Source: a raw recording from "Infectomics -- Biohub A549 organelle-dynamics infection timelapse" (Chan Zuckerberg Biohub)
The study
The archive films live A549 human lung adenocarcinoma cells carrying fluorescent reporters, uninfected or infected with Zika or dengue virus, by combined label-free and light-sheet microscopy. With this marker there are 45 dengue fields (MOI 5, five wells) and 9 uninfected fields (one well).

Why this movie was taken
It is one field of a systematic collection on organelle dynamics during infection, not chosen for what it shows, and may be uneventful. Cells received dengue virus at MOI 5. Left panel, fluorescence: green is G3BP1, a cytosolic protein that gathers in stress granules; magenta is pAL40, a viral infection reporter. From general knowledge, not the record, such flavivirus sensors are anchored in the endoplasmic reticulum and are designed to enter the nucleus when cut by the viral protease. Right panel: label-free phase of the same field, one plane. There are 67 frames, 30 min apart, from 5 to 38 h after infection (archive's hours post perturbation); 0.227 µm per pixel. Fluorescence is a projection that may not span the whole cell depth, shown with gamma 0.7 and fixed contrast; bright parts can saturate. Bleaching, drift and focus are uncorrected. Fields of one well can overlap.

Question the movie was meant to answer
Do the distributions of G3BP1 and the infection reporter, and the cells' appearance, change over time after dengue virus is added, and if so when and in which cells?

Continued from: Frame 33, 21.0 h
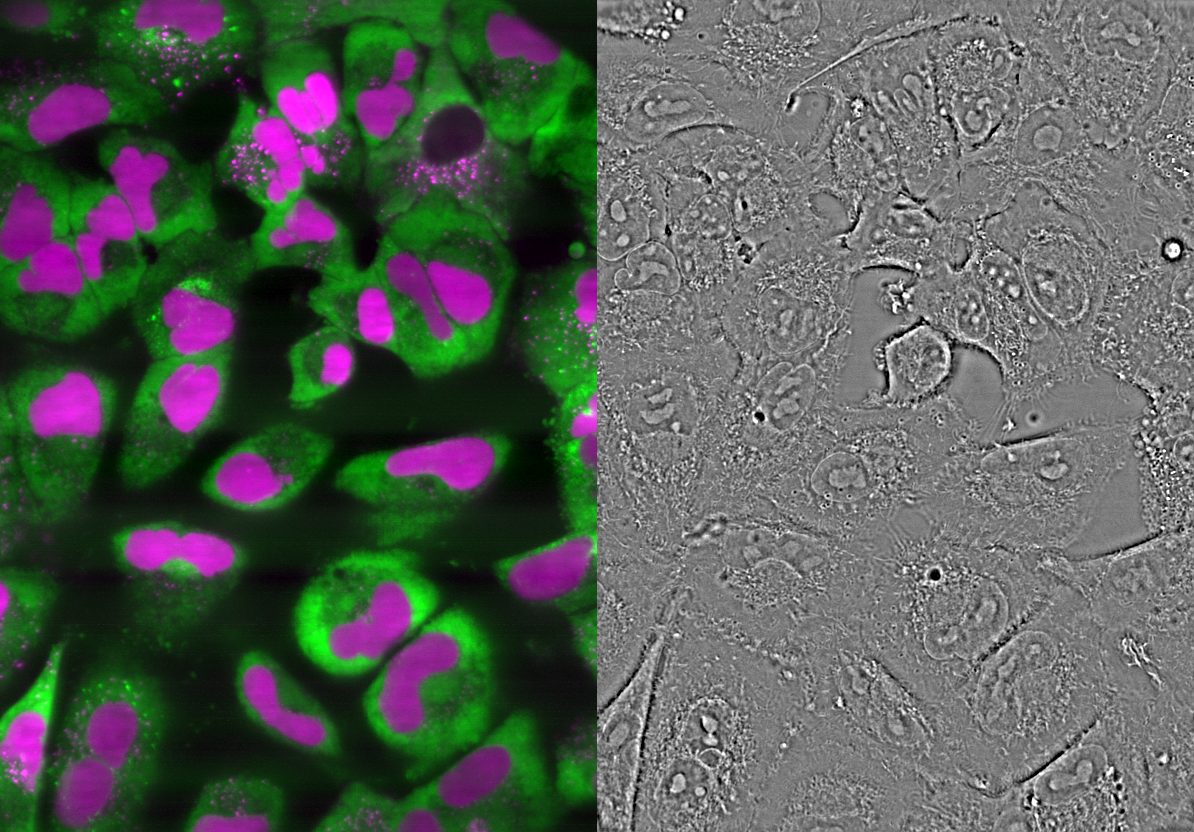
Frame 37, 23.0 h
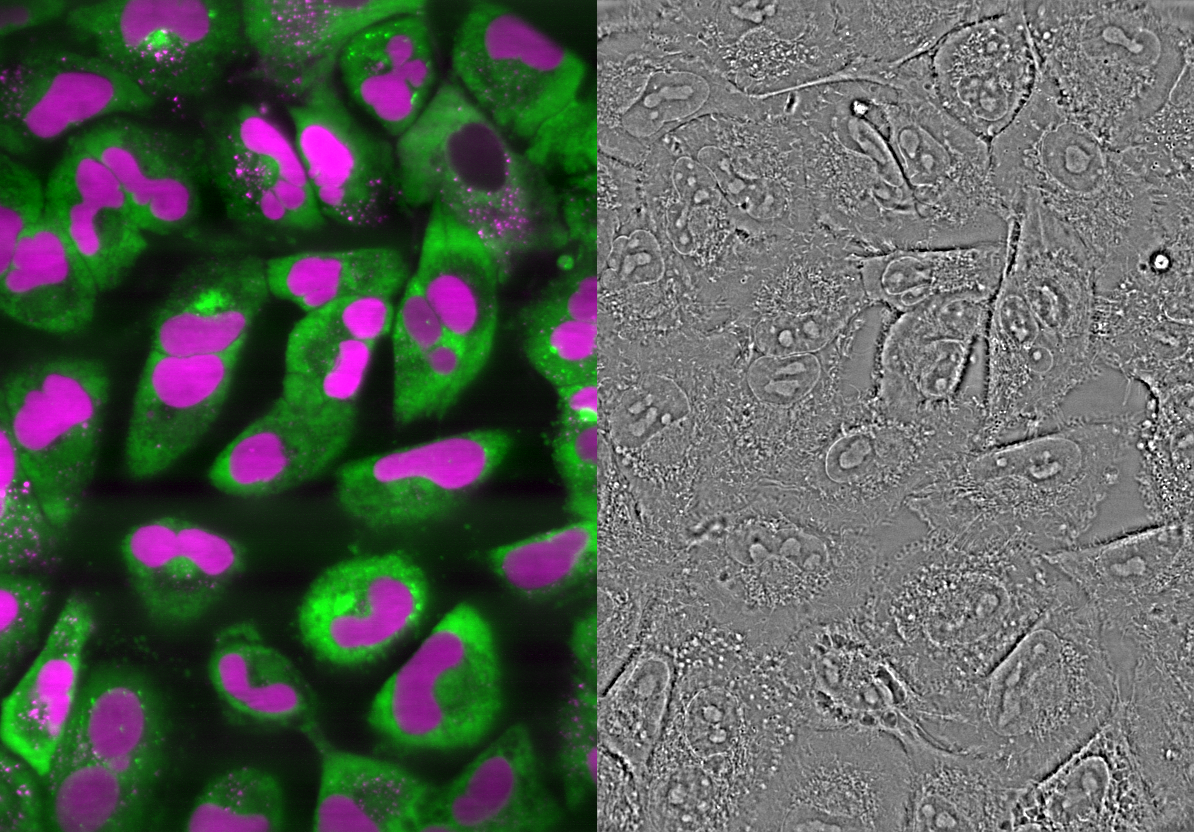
G3BP1 condensation spreads to more cells, often as a juxtanuclear body, and the first large vacuoles appear. In the cell just below the upper chain, the patch brightens and compacts against the nucleus through 23.0 h. The puncta-bearing cell at the top edge has scattered foci by 21.0 h and gathers G3BP1 beside its nucleus from 21.5 h into a compact body by 23.0 h. In the upper droplet-rich cell, a patch grows inside the nuclear concavity from about 22.0 h, a zone previously poor in G3BP1. The tall overlapping pair, which condensed G3BP1 at 18.0 h and cleared it, has new foci between its nuclei at 23.0 h. Transport to the centrosome could place these bodies, but recruitment to viral membranes or an aggresome is possible; dengue-2 subgenomic RNA binds G3BP1 in other work (PMC4081823). Neither is labelled here.

The binucleate cell that made fleeting G3BP1 bodies at 17.5 h develops G3BP1-free vacuoles around its nuclei by 21.5–22.0 h. The small curved-nucleus cell retracts and gains its own ring of vacuoles from 22.5 h, its nuclear pAL40 still contained; that favours injury or swollen compartments over mitosis. No new division is evident, and the pAL40-poor nucleus remains dark.

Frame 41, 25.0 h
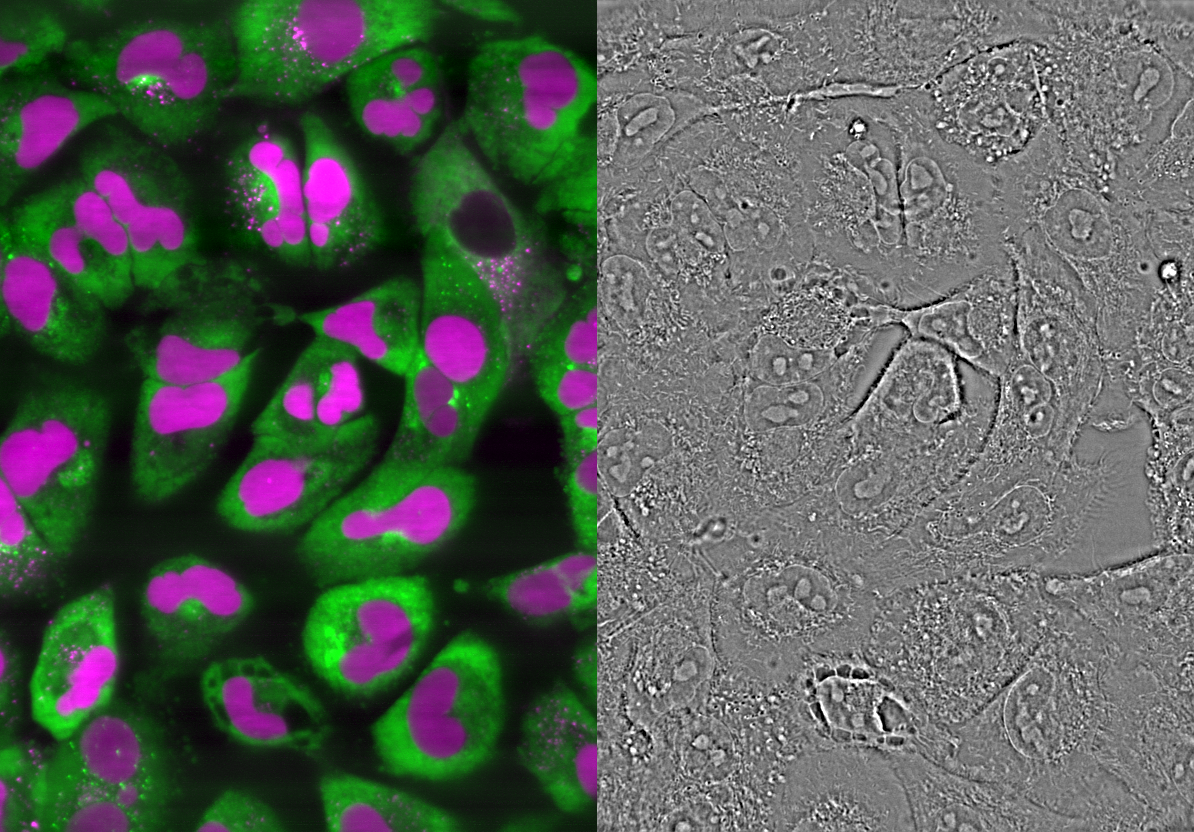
G3BP1 condensation keeps turning over and recurs in one cell, while another becomes severely vacuolated. In the cell just below the upper chain, the juxtanuclear patch is compact at 23.5 h, blurs by 24.0 h and is faint by 25.0 h; this argues against a stable aggresome and fits dissolving granules. In the tall overlapping pair, scattered G3BP1 foci around the rounder nucleus rise about fourfold between 24.0 and 25.0 h. The same cytoplasm condensed at 18.0 h and was nearly clear by 19.5 h, so this is a second round, as expected if stress signalling switches on and off; overlap of the two cells leaves ownership of some foci uncertain. G3BP1 also gathers in the nuclear concavity of the puncta-rich pair's left cell from 24.0 h.

The vacuoles of the small curved-nucleus cell enlarge by 24.0 h into big G3BP1-free compartments around its edge, while its nuclear pAL40 stays contained. In Zika infection, ER-derived vacuoles can precede paraptosis-like death (PMC6971992), but the vacuole membranes are unlabelled here and death is not yet seen.

One lobe in the central cell loses pAL40 at 24.0–24.5 h and is bright by 25.0 h; transient envelope rupture or movement out of focus could explain this.

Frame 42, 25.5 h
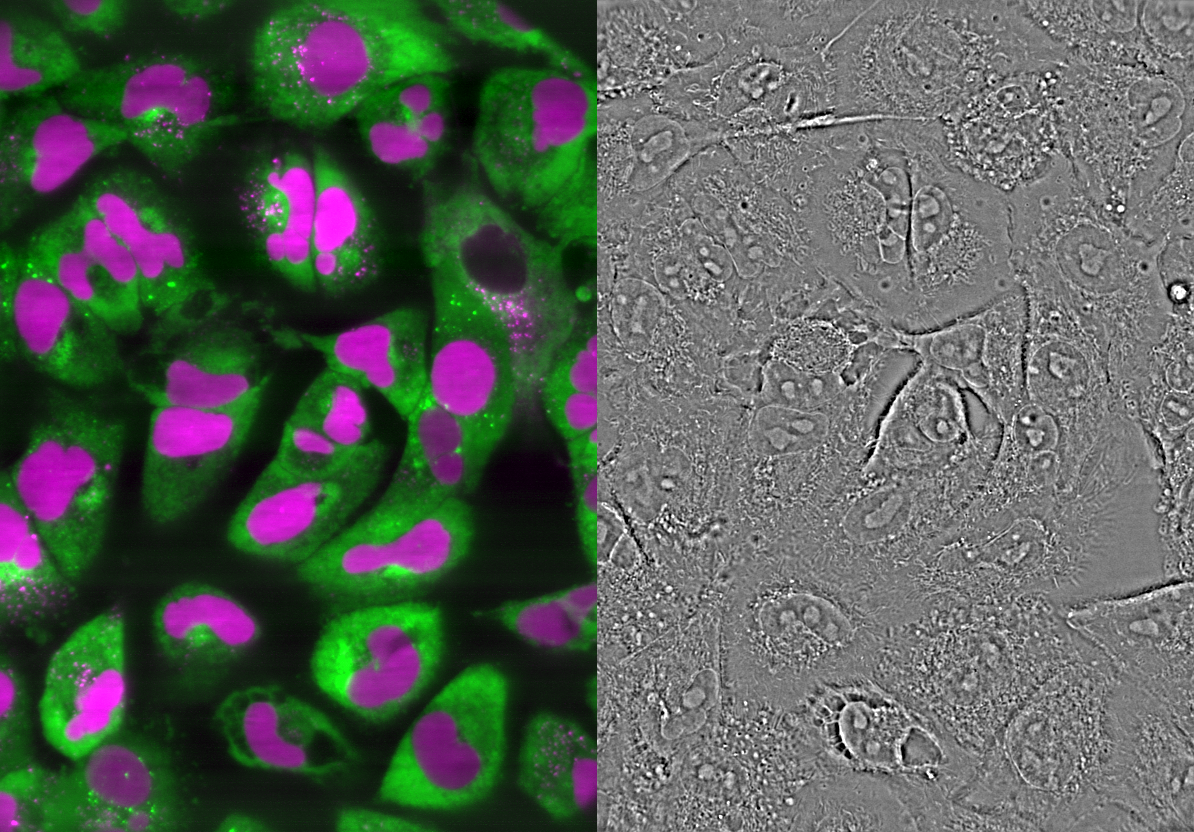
G3BP1 condensation begins in another group of cells. In the upper-left cluster of lobed-nucleus cells, G3BP1 is mostly diffuse at 25.0 h, and by 25.5 h scattered bright foci lie in the cytoplasm of several cells. The tall cell beside the pAL40-poor one keeps its foci. Elsewhere G3BP1 stays gathered in the nuclear hollows of the bean-shaped and dumbbell-nucleus cells, and beside the large curved nucleus. The cell just below the upper chain still holds a textured patch, slightly clearer than at 25.0 h, so its condensate had probably loosened rather than fully dissolved, although focus could contribute. Scattered and juxtanuclear forms therefore coexist, as expected if each cell is at its own stage of assembly or fusion.

The vacuolated cell is still attached and keeps pAL40 in its nucleus. Its swollen compartments have therefore not been followed by nuclear leakage or visible death.

In the central cell, the lobe that had dimmed remains filled with pAL40 but is narrower, which fits a resealed or refocused compartment. The pAL40-poor nucleus remains dark despite reporter-rich puncta next to it, so that cell still shows no sign of sensor cleavage.

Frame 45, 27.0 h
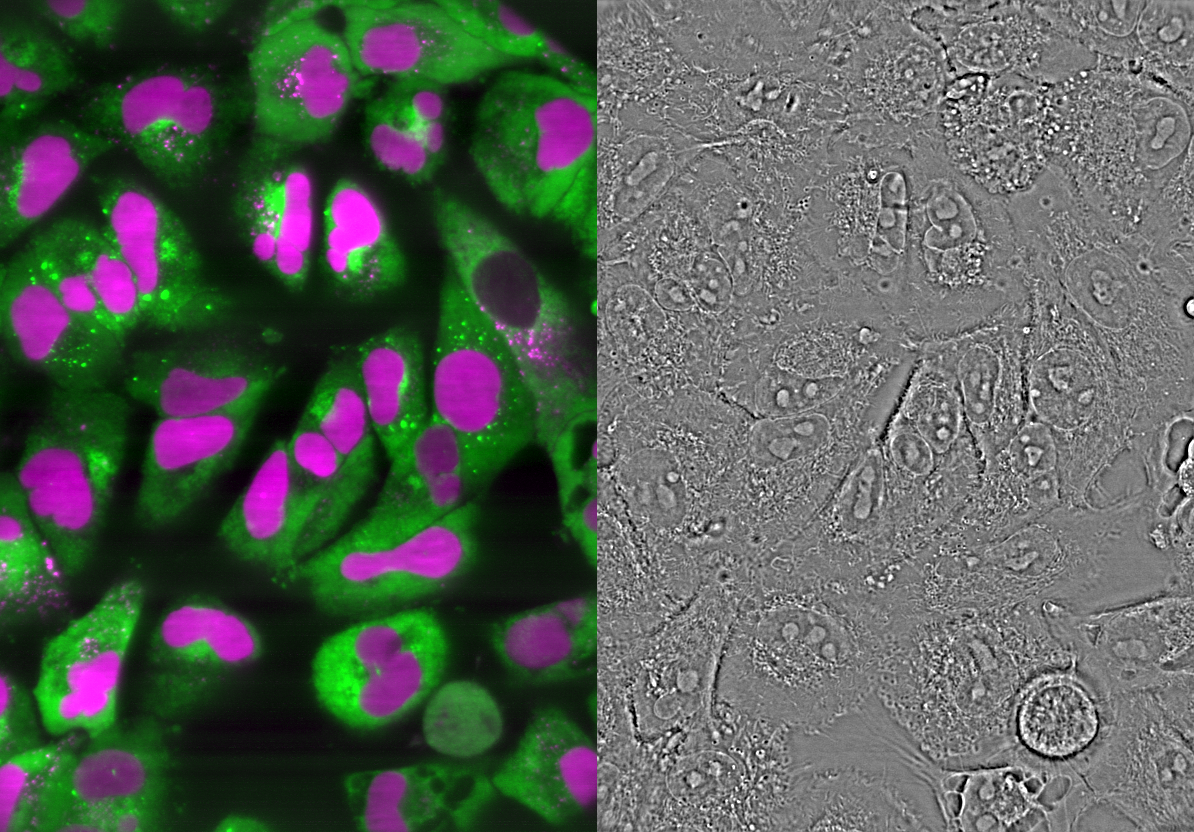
A strong G3BP1 condensation sweeps the upper-left cluster while other cells still divide. Foci there roughly triple from 25.5 h to 26.5 h and several adjoining lobed-nucleus cells fill with bright bodies within an hour, so neighbours can respond together; shared timing of infection, a local signal or common ancestry could explain it. Foci also multiply around the large round nucleus beside the pAL40-poor cell, and G3BP1 brightens next to both nuclei of the closely apposed pair. The dumbbell-nucleus cell's patch instead fades by 26.5 h.

The G3BP1-rich cell beside the vacuolated one is a ball by 26.0 h, its nuclear pAL40 dispersed and G3BP1 spread evenly except over chromosome-like dark patches. It stays round through 27.0 h, whereas the cell at the top edge disperses its pAL40 by 26.5 h and has two refilled nuclei by 27.0 h. Infection could be slowing spindle assembly, but an hour may be ordinary variation. Most visible pAL40 puncta go to one of the top daughters, as expected if they are discrete bodies.

The vacuolated cell remains attached with nuclear pAL40. A cell at the right margin shows similar G3BP1-free holes by 27.0 h, suggesting that this injury is not unique.

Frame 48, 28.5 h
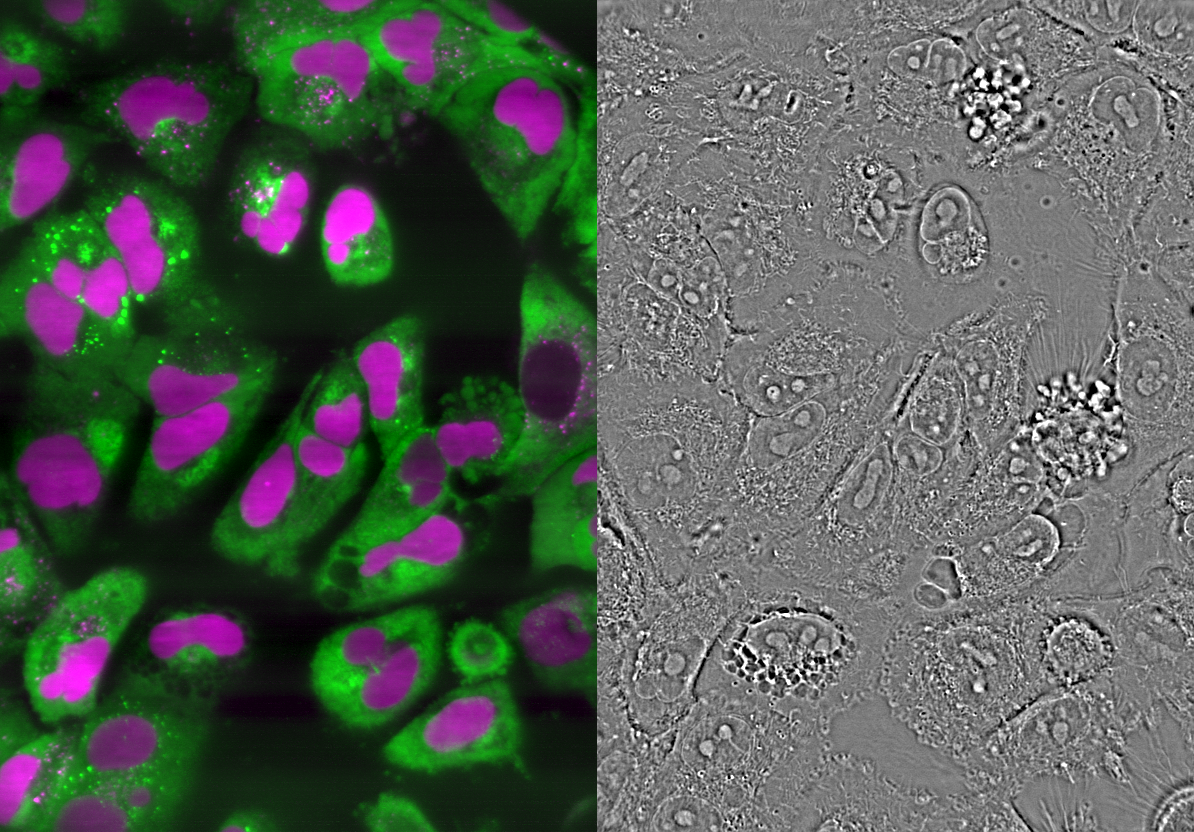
Infected cells now begin to die, by abrupt blebbing. The large round-nucleus cell beside the pAL40-poor one is spread at 28.0 h and a mass of blebs around a shrunken nucleus at 28.5 h; this cell had condensed G3BP1 at 18.0 h and again from 25.0 h, and its foci had begun to shrink. The lobed-nucleus, droplet-rich cell above the closely apposed pair also collapses into blebs, losing nearly all reporter signal, probably through membrane rupture, or by lifting out of the light sheet. Such abrupt blebbing fits apoptosis, but caspases are unlabelled.

Vacuolation is slower and not yet linked to death: the bean- and dumbbell-nucleus cells gain peripheral G3BP1-free holes from 27.5 h while retaining nuclear pAL40, as swollen ER would allow. The first of the strongly vacuolated cells rounds at 27.5 h and leaves its place. The pAL40-poor cell shows neither change.

The mitotic ball divides unequally by 27.5 h, so its delay was modest; one daughter spreads with pAL40 in its nucleus, while the small sister stays round without a clear pAL40-filled nucleus. In the upper-left lobed-nucleus cluster G3BP1 foci coarsen, showing that granule-bearing cells can still be attached.

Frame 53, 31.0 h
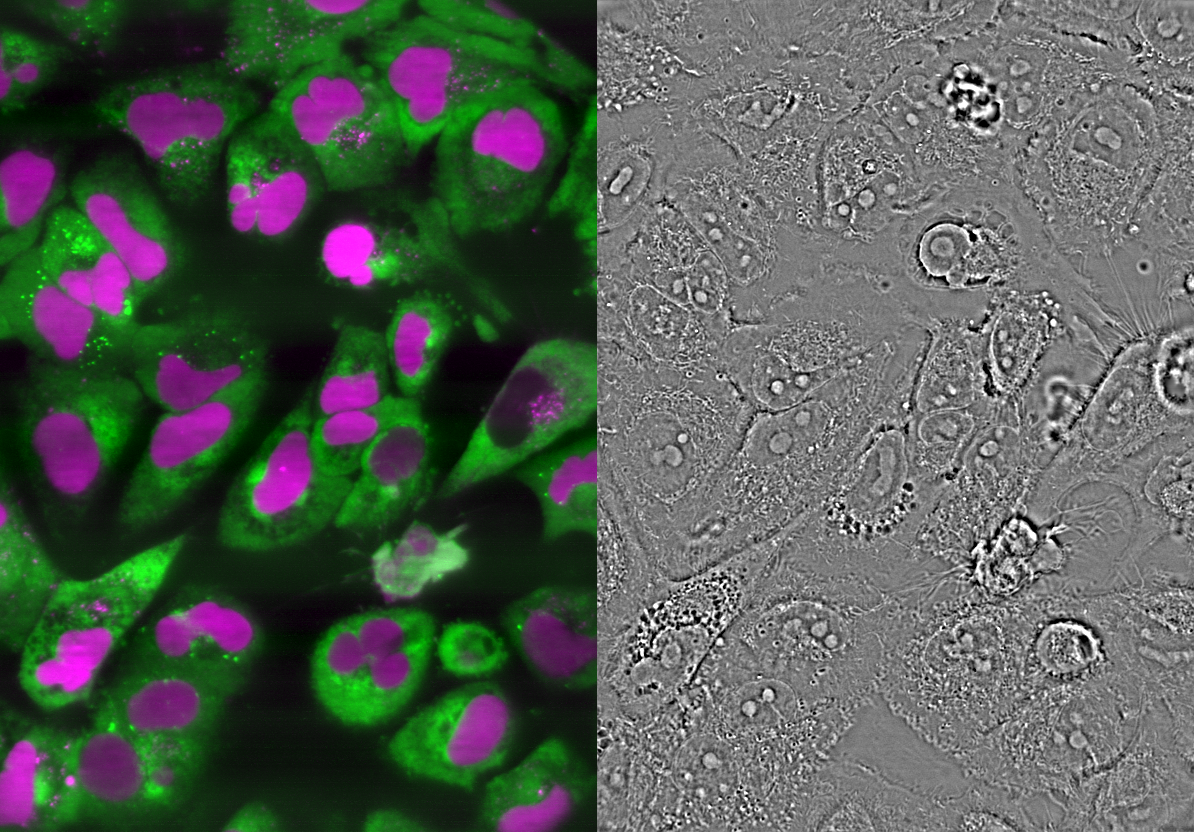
Vacuolation proves recoverable, although one cell collapses soon after recovering. The ring of vacuoles around the elongated nucleus above the two paler nuclei shrinks by 29.5 h and is largely gone by 30.0 h; that cell stays spread with pAL40 in its nucleus. The dumbbell-nucleus cell also loses its holes by 29.5 h and rebuilds a G3BP1 patch in its nuclear hollow, yet retracts at 30.0 h onto radiating fibres, its nuclear pAL40 mixing into the shrunken cytoplasm by 31.0 h. Visible vacuoles therefore do not mark the moment of death. New vacuoles ring the elongated-nucleus cell beside the stacked pair from 29.0 h, then the puncta-bearing cell at lower left.

The blebbing cell detaches, leaks nuclear pAL40 by 29.5 h and disintegrates, probably through nuclear envelope failure. The bright-nucleus cell rounds by 30.0 h and its cytoplasmic G3BP1 dims by 30.5 h, but a thin sheet then spreads from one side, with granular cytoplasm and a compact pAL40-filled nucleus, so it is probably thinning and re-spreading rather than lysing.

In the upper-left lobed-nucleus cluster, scattered G3BP1 foci thin into a juxtanuclear patch. The pAL40-poor cell stays healthy, elongating as puncta gather beside its nucleus.

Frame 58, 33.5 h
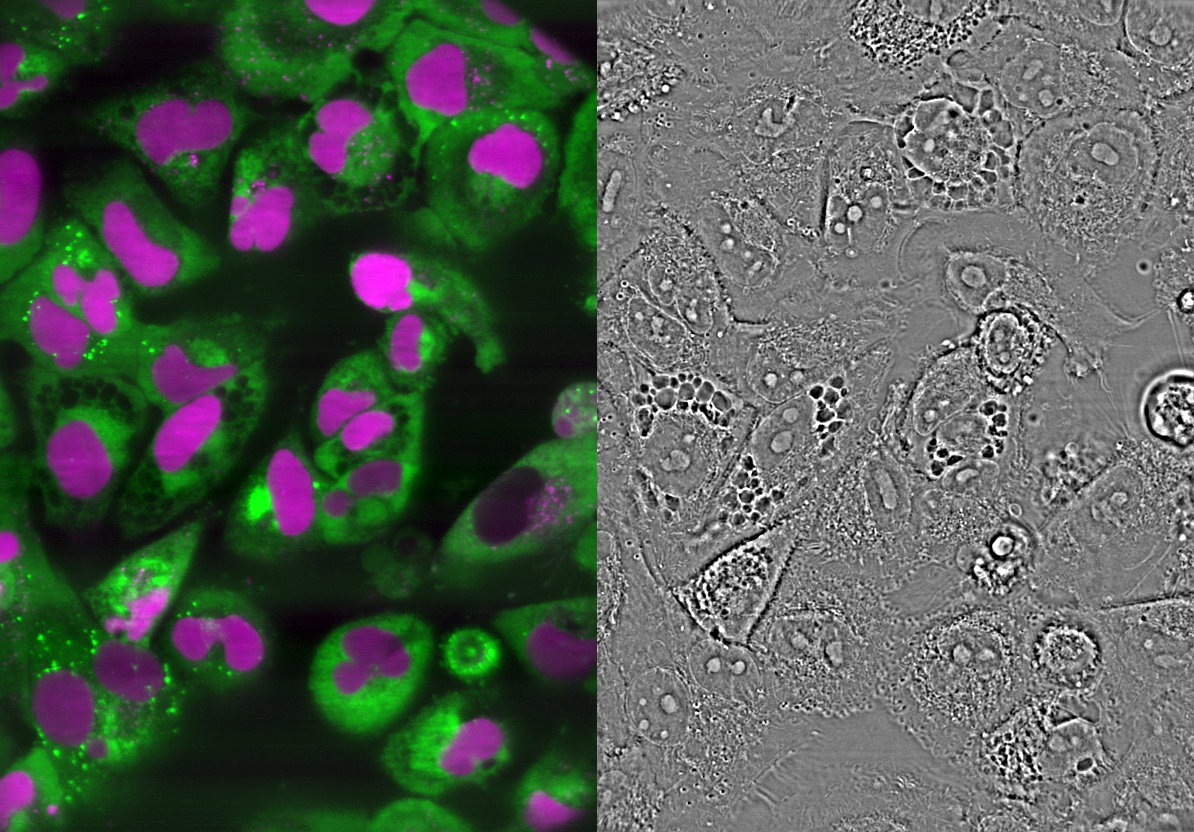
Vacuolation now spreads to many cells, as a partly reversible stress. Large G3BP1-free compartments appear around the large round-nucleus cell and its elongated-nucleus neighbour by 32.0 h, then around the stacked pair and an upper lobed-nucleus cell by 33.0–33.5 h. The elongated-nucleus cell beside the stacked pair instead loses its vacuoles by 32.0 h, and the curved-nucleus cell at upper left gains and loses a ring within about 1.5 h. Such quick reversal suggests osmotic swelling and shrinkage of ER or endosomal compartments, though their membranes are unlabelled.

G3BP1 reorganises independently: as the recovered cell loses its vacuoles it builds a bright juxtanuclear body, complete within about 1.5 h and then held, while foci multiply in the lower-left pair and the upper-left cluster's patch breaks into scattered foci, so consolidation is not one-way.

The collapsed dumbbell-nucleus cell balloons into smooth blebs, then both reporters fade by 33.0 h, fitting lysis. The bright-nucleus cell goes on re-spreading with a filled nucleus, so rounding alone does not mean death. The pAL40-poor nucleus stays dark, even as a rounded, reporter-bearing cell settles against that cell from 32.0 h.

